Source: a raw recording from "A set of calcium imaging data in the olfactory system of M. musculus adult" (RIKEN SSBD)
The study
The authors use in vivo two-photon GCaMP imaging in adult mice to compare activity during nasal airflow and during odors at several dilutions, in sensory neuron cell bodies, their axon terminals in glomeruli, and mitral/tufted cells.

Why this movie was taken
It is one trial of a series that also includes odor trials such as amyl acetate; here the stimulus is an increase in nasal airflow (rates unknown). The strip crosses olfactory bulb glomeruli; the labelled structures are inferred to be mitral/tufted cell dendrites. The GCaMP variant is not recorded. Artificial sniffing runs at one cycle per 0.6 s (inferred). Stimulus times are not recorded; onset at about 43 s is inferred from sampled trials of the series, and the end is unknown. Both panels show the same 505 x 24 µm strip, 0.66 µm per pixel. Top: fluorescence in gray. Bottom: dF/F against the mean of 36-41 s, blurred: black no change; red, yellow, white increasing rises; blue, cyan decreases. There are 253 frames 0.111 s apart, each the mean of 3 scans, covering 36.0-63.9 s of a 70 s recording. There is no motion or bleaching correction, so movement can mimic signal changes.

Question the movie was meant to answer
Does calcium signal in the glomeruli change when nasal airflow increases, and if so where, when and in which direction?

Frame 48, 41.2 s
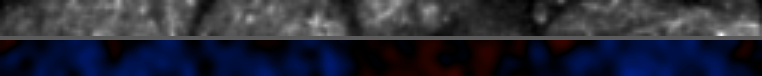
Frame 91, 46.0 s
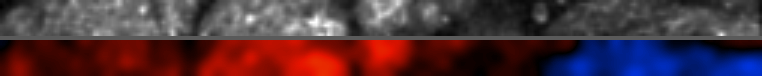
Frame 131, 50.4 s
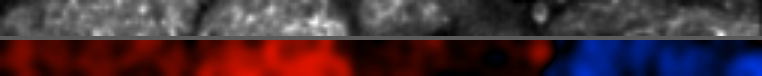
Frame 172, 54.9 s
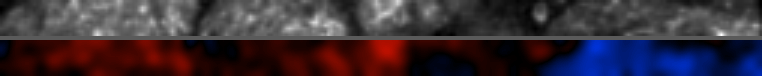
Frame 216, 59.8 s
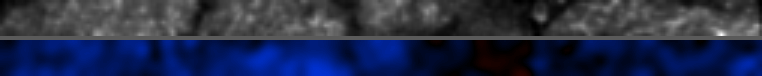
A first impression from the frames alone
The second glomerulus changes from sustained to sniff-locked excitation, ending its early phase rather abruptly near 47 s. In the kymograph, from about 43.8 to 47 s the second glomerulus stays high with shallow sniff modulation. Near 47.1 s the level drops within about one sniff, and afterward the signal falls close to baseline between pulses until about 55.5 s. At 45.5 s the first and the third's near side are close to baseline while the second is still strongly raised, so the long tonic phase is particular to the second. Smooth adaptation would predict a gradual decline, so a drop on this scale may mean that a regenerative or recurrent tuft depolarisation ended, or that local inhibition became effective. Known from other work: external tufted and mitral cells can show long-lasting depolarisations within glomeruli. The mechanism here is inference, and indicator saturation or slow indicator decay could also flatten the early pulses.

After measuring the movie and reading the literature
Glomerulus response to airflow falls unevenly, still pulsing
In a single airflow trial, one of four olfactory bulb glomeruli started late, stayed high for about five sniffs and then lost about 0.2 of its raised calcium signal over one to two sniffs, but it pulsed with every sniff measured, so a switch from a sustained to a pulsing state is not shown and the cause of the fall is untested.

There is only one airflow trial of this field, so whether the event near 47 s is fixed in time cannot be tested, and nothing here measures its cause.

When nasal airflow rose at about 43 s, the four glomeruli in the strip answered differently. The first and the near side of the third jumped on the first sniff (+0.61 and +0.96). The second barely responded on its left side, weakly on its right, and built up over the next sniffs. The fourth was suppressed until about 55 s.

The reader saw the second glomerulus change from a sustained to a sniff-locked state near 47 s. The fall is there, in one of four glomeruli. Averaged over whole sniffs, its left half goes 0.59, 0.56, 0.52, 0.50, 0.44, then 0.28, 0.19, and all 20 sub-blocks fall most at that point. Saturation, motion and focus do not explain it, and averaging would only blur it. A step at that time is favoured in 7 of 8 analysis windows in the left half, but in only 2 of 8 in the right half, the side the reader named. Smooth decay with correlated noise rarely imitates the left-half step (0-1.7% of runs).

The change of state is not there. Sniff pulses continue in 17 of 17 cycles measured, with similar absolute size before and after. One measurement goes the reader's way: relative to level, modulation in the right half is shallower before 47 s (0.15) than after (0.22-0.23). In the left half it is not. The 45.5 s comparison misled because that frame catches the first and third glomeruli in a sniff trough; their sniff means were 0.27 and 0.50.

Is the fall special? In this movie it is the only jump of 0.12 or more in the second glomerulus outside onset and offset, which counts against my reading. In the amyl acetate movie the same glomerulus makes three such jumps, two up and one down. I therefore favour ordinary adaptation plus a gain fluctuation lasting a few sniffs, at about 55%. A recurrent plateau and delayed inhibition stay possible at about 15% each.

The nearest paper I opened, PMC8059884, reports adapting, facilitating and tonic glomerular patterns over successive odor inhalations. Long-lasting depolarisations are known in slices. What would be left as new is a single uneven fall during airflow. The probable source paper, Iwata and colleagues 2017 (inferred), could not be opened. Repeated airflow trials of this field, fitted sniff by sniff, would settle it.

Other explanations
1. A glomerular plateau (recurrent long-lasting depolarisation) recruited one sniff late and ending near 47 s, about 15%. For: late build-up, about 3.4 s duration, fall in 20 of 20 sub-blocks, sole jump in the trial, shallower relative modulation in the right half. Against: absolute modulation persists in 17 of 17 cycles, step weak in the right half, one trial. Needed and not possible here: repeats, voltage or glutamate.

2. Delayed local inhibition becoming effective near 47 s, about 15%. For: same fall. Against: G1 and G4 show no event at 47 s (0 of 8 windows each). Inhibition not measured.

3. A step in the airflow or in an odor carried by it, about 8%. Against: G1 changes by at most -0.03 per sniff at 46.5-47.5 s. A contaminant seen by G2 alone is not excluded.

4. Motion, focus, saturation or display, about 4%. Against: checks. A small axial shift confined to G2 is unlikely but not excluded.

5. Slow indicator, about 3%. It would smooth a fall; the same pixels follow 0.6 s pulses.

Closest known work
Nearest opened: PMC8059884 (passages). Glutamate and calcium of mitral/tufted cells show adapting, facilitating and tonic patterns over successive inhalations, differing between glomeruli. Same: mixed tonic and pulsed signal, glomerulus-specific adaptation. Different: odor rather than airflow; no one-sniff step in the passages read. Left as new at most: the uneven fall during an airflow step, seen once.

PMC5719977 (opened, passages): mean mitral cell calcium peaks at about 2 s and falls to about 50% by 15 s of continuous odor. Same: adaptation. Different: odor, slower.

PMC8664379 (opened, passages): mentions glomerulus-wide long-lasting depolarisations in slices, citing Carlson 2000. Same: the proposed mechanism exists. Different: slice, no airflow.

PMC7378796 (opened, passages): sniff-locking of sensory and projection neurons. Different: no step described in the passages read.

PMC3027679 (not opened, abstract opening only): nasal flow rate and bulbar odor response in rat.

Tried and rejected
- My own earlier claim that G2 makes similar jumps elsewhere in this movie (49.9-51 s): rejected, no other jump reaches 0.12.
- Double exponential: did not beat the step in G2 at the phase tested (left half AICc -104.1 v -116.2).
- Saturation, motion, focus, repeated frames: none explains the fall.
- A bulb-wide event at 47 s: G1 and G4 show none.
- Averaging or excerpting: one-sniff means widen a fall and cannot sharpen it; averaging 3 scans spans 0.11 s; the unaveraged trace and the colour panel show the fall too. The fixed 36-41 s reference rescales but cannot create a step. The narrow single-plane strip cannot exclude a change outside it.
- Single-frame comparison at 45.5 s: rejected, sniff phases differ.

